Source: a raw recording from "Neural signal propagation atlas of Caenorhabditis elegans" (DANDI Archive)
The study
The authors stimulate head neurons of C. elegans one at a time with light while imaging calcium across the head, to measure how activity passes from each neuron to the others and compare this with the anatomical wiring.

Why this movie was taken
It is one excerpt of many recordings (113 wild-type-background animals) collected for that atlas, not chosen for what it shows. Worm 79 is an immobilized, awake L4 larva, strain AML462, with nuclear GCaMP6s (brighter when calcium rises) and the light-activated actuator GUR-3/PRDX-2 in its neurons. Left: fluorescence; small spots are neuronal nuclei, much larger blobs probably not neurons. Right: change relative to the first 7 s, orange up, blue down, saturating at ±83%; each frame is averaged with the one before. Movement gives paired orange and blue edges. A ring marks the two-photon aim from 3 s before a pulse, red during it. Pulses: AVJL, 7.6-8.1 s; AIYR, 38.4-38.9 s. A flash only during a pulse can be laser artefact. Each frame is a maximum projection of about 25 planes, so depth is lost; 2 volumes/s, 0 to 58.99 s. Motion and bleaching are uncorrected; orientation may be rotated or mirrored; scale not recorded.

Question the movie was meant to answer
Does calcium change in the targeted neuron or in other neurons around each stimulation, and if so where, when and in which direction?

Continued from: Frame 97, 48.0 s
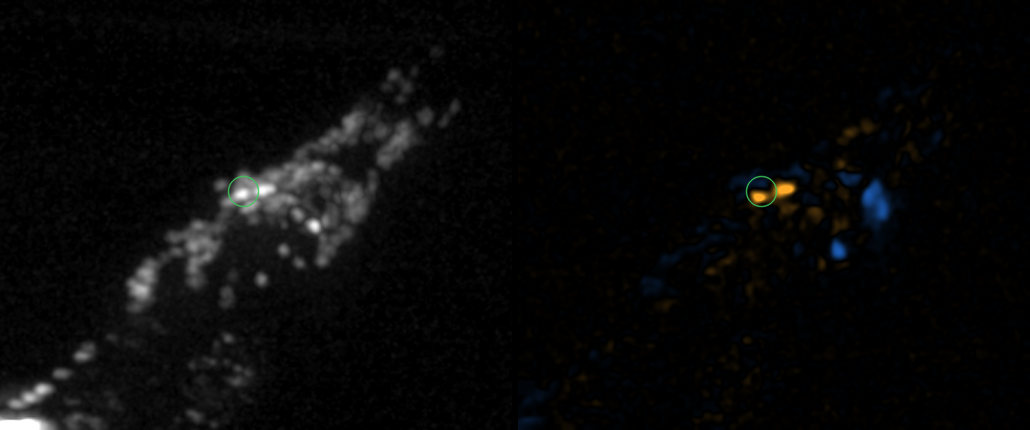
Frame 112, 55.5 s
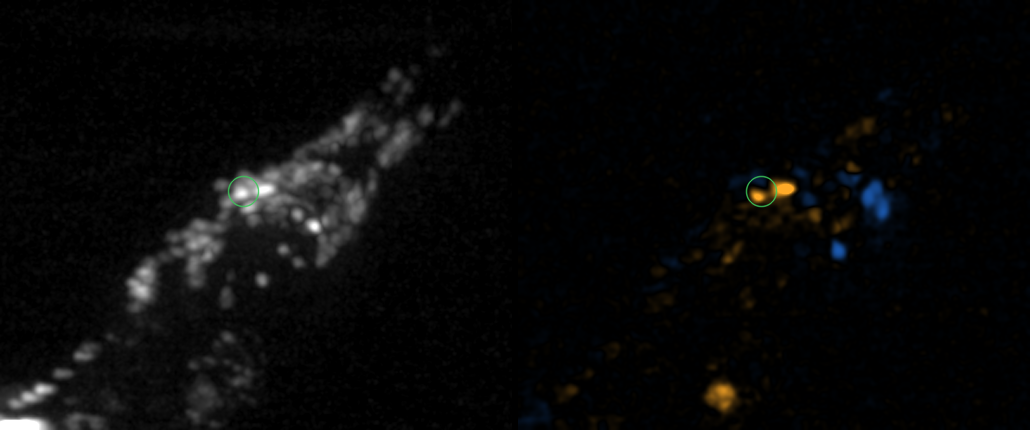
The two neurons at AIYR's aim point are now holding high calcium rather than firing a brief transient. The nucleus inside the ring eases slightly from its peak, while its noseward neighbour completes its climb by about 50 s and keeps it undiminished at 55.5 s, 16-17 s after the pulse. Ongoing depolarization, probably from a slow actuator, shared input, coupling or intrinsic persistence, explains this better than slow clearance of one calcium pulse. A plateau that builds late and outlasts the light also occurred beside AVJL's site; two aimed sites switching on in turn after their own pulses favours recruitment by stimulation over an unrelated spontaneous state, without excluding it.

The former plateau has largely waned: the nose-side nucleus at AVJL's aim point is back at baseline and the farthest noseward one nearly so, while their middle neighbour keeps about 40-50% of extra signal. The low nose-side nuclei and the one that dimmed from 20 s do not recover.

The large, probably non-neuronal body near the ventral-cord end brightens abruptly between 54 and 55.5 s, its third rise, about 18 s after the second began. A roughly regular recurrence with steady surroundings favours its own episodic calcium rises, unrelated to AIYR.

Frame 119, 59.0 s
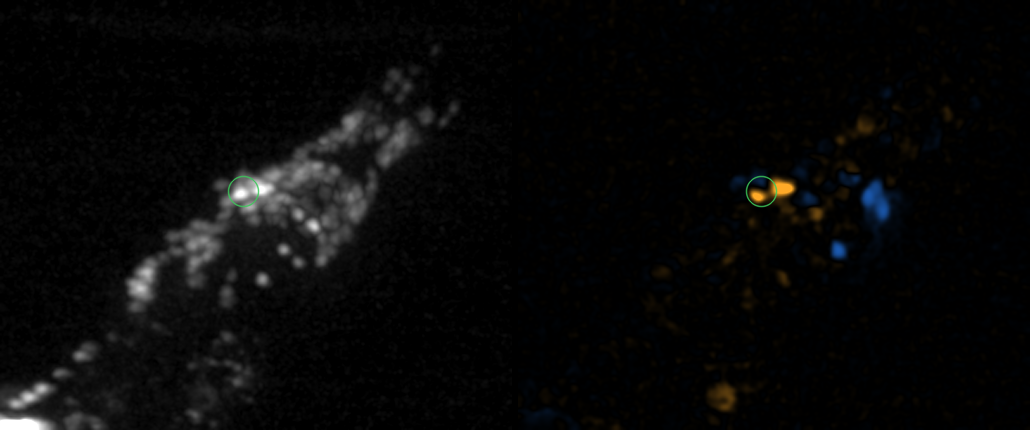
The two neurons at AIYR's aim point end the recording still holding high calcium, about 20 s after the pulse. The nucleus inside the ring and its noseward neighbour barely change from 55.5 to 59 s, both still roughly twice their baseline or more, so whatever depolarizes them is probably still acting. Their late, sustained rise, confined to the aim point and its immediate neighbour, is best explained by the light acting on AIYR or cells beside it, as at most aimed sites in other recordings of this dataset. One trial and the crowding leave a spontaneous state possible and the identities unproven.

The low nose-side nuclei and the one that dimmed from 20 s stay low to the end, about 60% and 70% below their starting levels, showing no recovery and no new fall tied to AIYR. Most other nuclei keep their brightness, so bleaching is not the cause; lasting inactivity is plausible, with a change of depth not excluded.

The large, probably non-neuronal body peaks around 55.5-56.5 s at more than three times its baseline and fades by 59 s to about a third of that rise, while the tissue around it stays visible. This third rise and fall, with successive peaks 17-18 s apart, strengthens the case for its own rhythmic calcium transients.

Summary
Neurons in the worm's head exchange graded signals through synapses, gap junctions and neuropeptides. Light on GUR-3/PRDX-2 should depolarize the targeted neuron, and nuclear GCaMP6s reports the calcium that follows. Before AVJL's pulse the network was near baseline, apart from small drifts. Diffuse laser haze appeared with the pulse (7.5-8.0 s) and soon vanished. From about 10.5-11 s a nucleus at the aim point, and then two noseward of it, gained calcium. The group stayed high, with dips, past 32 s and its members weakened at different rates late in the movie. A bright nose-side group fell steadily throughout, to nearly 60% below its start, and a separate nucleus fell about 70% from 20 s; neither recovered. AIYR's pulse brought haze again (38.5-39.0 s). From 42 s one nucleus at its aim point, and about 1 s behind it a neighbour, rose to more than twice baseline, and both were still high at 59 s. A large, probably non-neuronal body brightened three times, at about 19-25, 36-43 and 54-59 s. The neurons thus mostly showed slow, sustained states rather than brief transients.

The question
Yes in part: calcium rose at both aim points, after a delay, and in a few nearby nuclei. The AVJL-site rise began about 3 s after its pulse ended and was clear by 15.0 s; the AIYR-site rise began about 3 s after its pulse ended (absent or ambiguous at 39.5 s, present at 42-43 s, strong from 45.5 to 59.0 s). In five other recordings of this dataset, eight of nine aimed sites likewise rose 2-6 s after the pulse and stayed high for seconds to tens of seconds, whereas very few distant nuclei did. The delayed rises are therefore probably driven by the light. Crowding and projection still prevent naming the cells; AVH, for instance, lies almost where AVJ does [PMC8479555]. Flashes during pulses are best read as laser light. Decreases occurred in the nose-side group and one nearby nucleus, but one began before AVJL's pulse and the other 12 s after it, so inhibition is not shown. With one trial per target, spread from the targeted cell to its neighbours is suggested but not established.

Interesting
1. Two neighbouring neurons at AIYR's site switched about 1 s apart into a high-calcium state lasting over 12 s. They could be electrically coupled, share persistent input, or both be caught by the light. I am confident of the rise, fairly confident that stimulation caused it, and unsure of the coupling. Identify both cells by multicolour labelling, compare repeated pulses with pulses aimed beside the cells, and test gap-junction (*unc-7*, *unc-9*) and *unc-31* mutants.

2. One nucleus lost signal from about 20 s, during the AVJL-site plateau, and stayed about 70% down after most of that plateau waned. Most other nuclei kept their brightness, so bleaching does not explain it. This may be a lasting switch to an inactive state. Confidence is good for the decrease and low for inhibition. A calcium-independent red nuclear marker would separate a depth change from calcium.

3. The large body brightened three times, with peaks 17-18 s apart and the surrounding tissue barely changing, so a rhythmic calcium signal is more likely than repeated focus shifts. It might be intestinal, with leaky sensor expression. Defecation cycles are slower, about 45-50 s at 20 °C, but a faster underlying pacemaker of about 15 s has been suggested [PMC2409367]. I am confident of the recurrence, but unsure of its identity. Longer volumetric recordings with an intestinal marker would test this.

